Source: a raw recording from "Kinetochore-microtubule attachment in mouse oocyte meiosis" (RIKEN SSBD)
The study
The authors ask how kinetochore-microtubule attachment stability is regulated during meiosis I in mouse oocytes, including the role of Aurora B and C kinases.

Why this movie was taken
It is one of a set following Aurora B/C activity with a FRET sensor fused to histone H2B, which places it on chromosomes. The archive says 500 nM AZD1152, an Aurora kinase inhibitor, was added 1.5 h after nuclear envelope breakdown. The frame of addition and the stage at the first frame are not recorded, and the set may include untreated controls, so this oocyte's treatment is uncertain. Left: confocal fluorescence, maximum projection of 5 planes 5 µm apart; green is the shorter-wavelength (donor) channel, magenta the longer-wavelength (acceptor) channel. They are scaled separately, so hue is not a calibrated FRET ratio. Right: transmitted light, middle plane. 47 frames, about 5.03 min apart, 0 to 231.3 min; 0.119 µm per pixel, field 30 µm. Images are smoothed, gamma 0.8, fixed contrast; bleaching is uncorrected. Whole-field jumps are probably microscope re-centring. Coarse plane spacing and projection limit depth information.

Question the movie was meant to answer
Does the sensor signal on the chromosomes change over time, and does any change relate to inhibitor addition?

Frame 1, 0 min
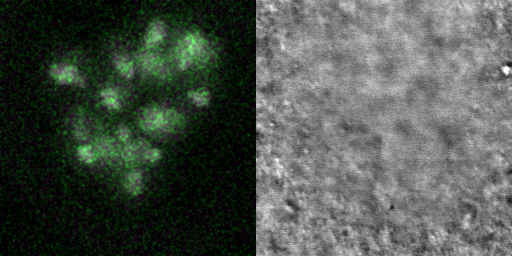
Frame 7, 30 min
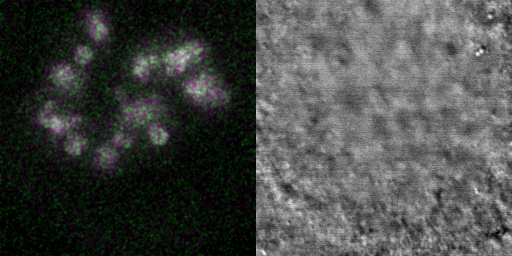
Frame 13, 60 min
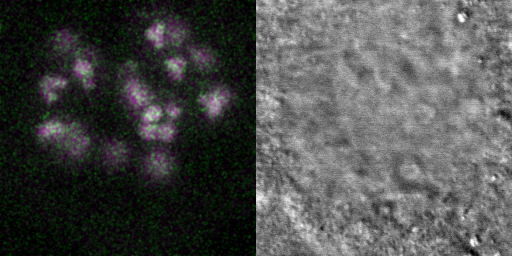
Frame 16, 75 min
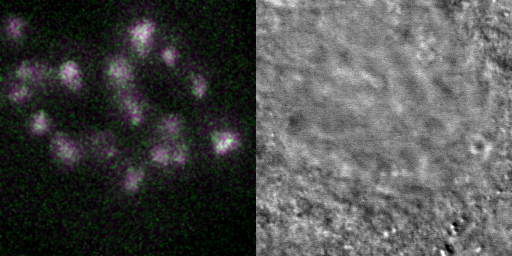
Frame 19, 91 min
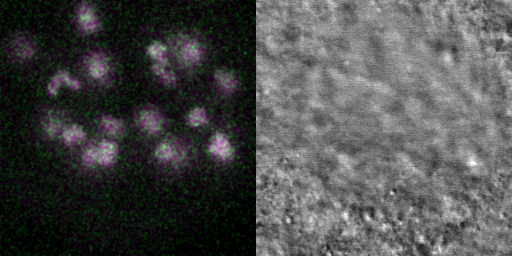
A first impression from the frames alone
Early one-off FRET gain across every chromosome, with no second step for the rest of the movie. The sensor turns from donor-dominated to a raised acceptor share between 0 and about 40 min. The notes measure a fall in donor with a rise in acceptor and a near doubling of their balance. Bleaching cannot raise the acceptor. The smooth approach to a plateau and its presence on all chromosomes fit an inhibitor spreading through the medium and lowering net Aurora B/C phosphorylation, if the sensor has the usual polarity. It is the only large sensor change in the movie and directly answers its question, but the addition frame is not recorded. Bivalents also become more discrete over the same minutes, so a stage-linked fall in kinase activity is the rival.

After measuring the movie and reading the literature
Kinase sensor on egg chromosomes switches once, early
In the first 40 minutes of the movie the Aurora-kinase sensor on the chromosomes of one mouse egg cell changes once, everywhere together, to what is probably its "kinase off" reading, most likely because the kinase-blocking drug was taking effect.

What cannot be tested comes first: the time of drug addition, the treatment of each oocyte and the sensor version are not in the record, and the source paper could not be opened. The cause below is therefore inference.

The change itself is real, in one of four oocytes. In L16 the donor falls 39% while the acceptor rises 23% over 40 minutes; their balance goes from 0.60 to 1.16 and peaks near 1.21. Five choices of mask and background give an 87-96% rise, against at most 13% over any equal window in the other three movies. Every resolved object rises, although overlapping chromosomes were not tracked. Saturation is negligible at the step, and the noise-derived channel gain is constant. Projection, smoothing or focus would mostly move both channels together, yet they move oppositely.

Details differ from the first description. There is a lag of about 8 minutes; part of the acceptor gain after 40 minutes is shared by the donor and is not FRET; and the plateau later falls by about 10%.

The best explanation is AZD1152 blocking Aurora B/C (about 82%). The H2B sensor gains FRET when dephosphorylated, as shown in HeLa cells (PMC4798973). L16 later makes a bridged division and resorbs the protrusion, as expected without Aurora B/C activity. L1, apparently untreated, forms a plate of stretched bivalents without anaphase and keeps a flat ratio. It argues against a stage-linked fall, but is a single oocyte of unknown sensor version.

The evidence against is that L22 and L23 also divide abnormally but show no step. They fit only with a further assumption: a phosphorylation-dead sensor, or inhibition before filming. Noise calibration places them near L16's plateau, and L1 near its start. However, when I simulated projected, smoothed images the method returned about 2.0 and 3.2 for true ratios of 3 and 6. It preserved the order, not the values, so the grouping is suggestive. I also withdraw my earlier claim that all three oocytes fail to align: L23's ring of bivalents may be a plate seen end-on.

The nearest paper opened is PMC4798973. What remains is the oocyte setting, which the file name indicates the authors filmed this set to show in Figure S6C; I could not check the figure. The result is sound, expected and useful mainly as a likely timestamp of drug action. A bistable switch would fit the lag, but drug entry fits equally well.

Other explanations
1. Stage-linked fall in Aurora B/C activity without drug: about 8%. For: bivalents become more discrete in the same minutes, and frame 1 stages are not matched. Against: 1 of 1 apparently untreated oocyte (L1) goes from prometaphase ring to plate with A/D within 5%. L1 could carry a non-responsive sensor or have passed that stage already, so it does not exclude this.
2. Acceptor maturation or sensor loading as main cause: about 4%. For: both channels rise together after frame 9. Against: donor falls 39% first.
3. Donor bleaching, photoconversion, laser or detector change: about 3%. Against: 0 of 3 other movies show it, gain ratio constant, donor stable after frame 9, acceptor rises.
4. Focus, overlap, projection or loss from field: about 3%. Against: channels move oppositely, and L23's large focus/field jumps barely change its ratio (about 1.15-1.31 while summed signal changes twofold).

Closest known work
Nearest, opened: PMC4798973 (passages read). H2B-targeted Aurora B FRET sensor in HeLa cells; phosphorylation lowers FRET; ZM447439 moves cells between low- and high-FRET states, including inhibitor added during filming. Same: sensor principle and direction. Differs: mitosis, another inhibitor, many cells. Left as new: only the oocyte setting, which the source experiment was itself designed to show.
Opened: PMC7363986 (passages read). Cites the source study for AZD effects on attachments and for pS55-Hec1 falling when Aurora B/C is inhibited. No FRET.
Not opened, search results only: PMC3937256, PMC8590096.

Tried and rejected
Withdrawn from my first version: 'L16, L22 and L23 all fail to align'. L23 shows a ring of separate bivalents in frames 22-30 that may be a plate seen end-on, so misalignment is not shown there. Polar-body resorption is clear only in L16; in L23 a protrusion appears and disappears, and in L22 only a bleb or indentation is seen near the cortex.
Weakened: the noise calibration. Absolute values depend on band (L16 plateau 4.7-6.9), and simulation shows downward, compressive bias. 
Also withdrawn: asynchrony 'at most about 2 min', because projection, watershed merging and lack of tracking make that bound unsafe.
Background-noise SD as a scale: rejected, varies within each movie.

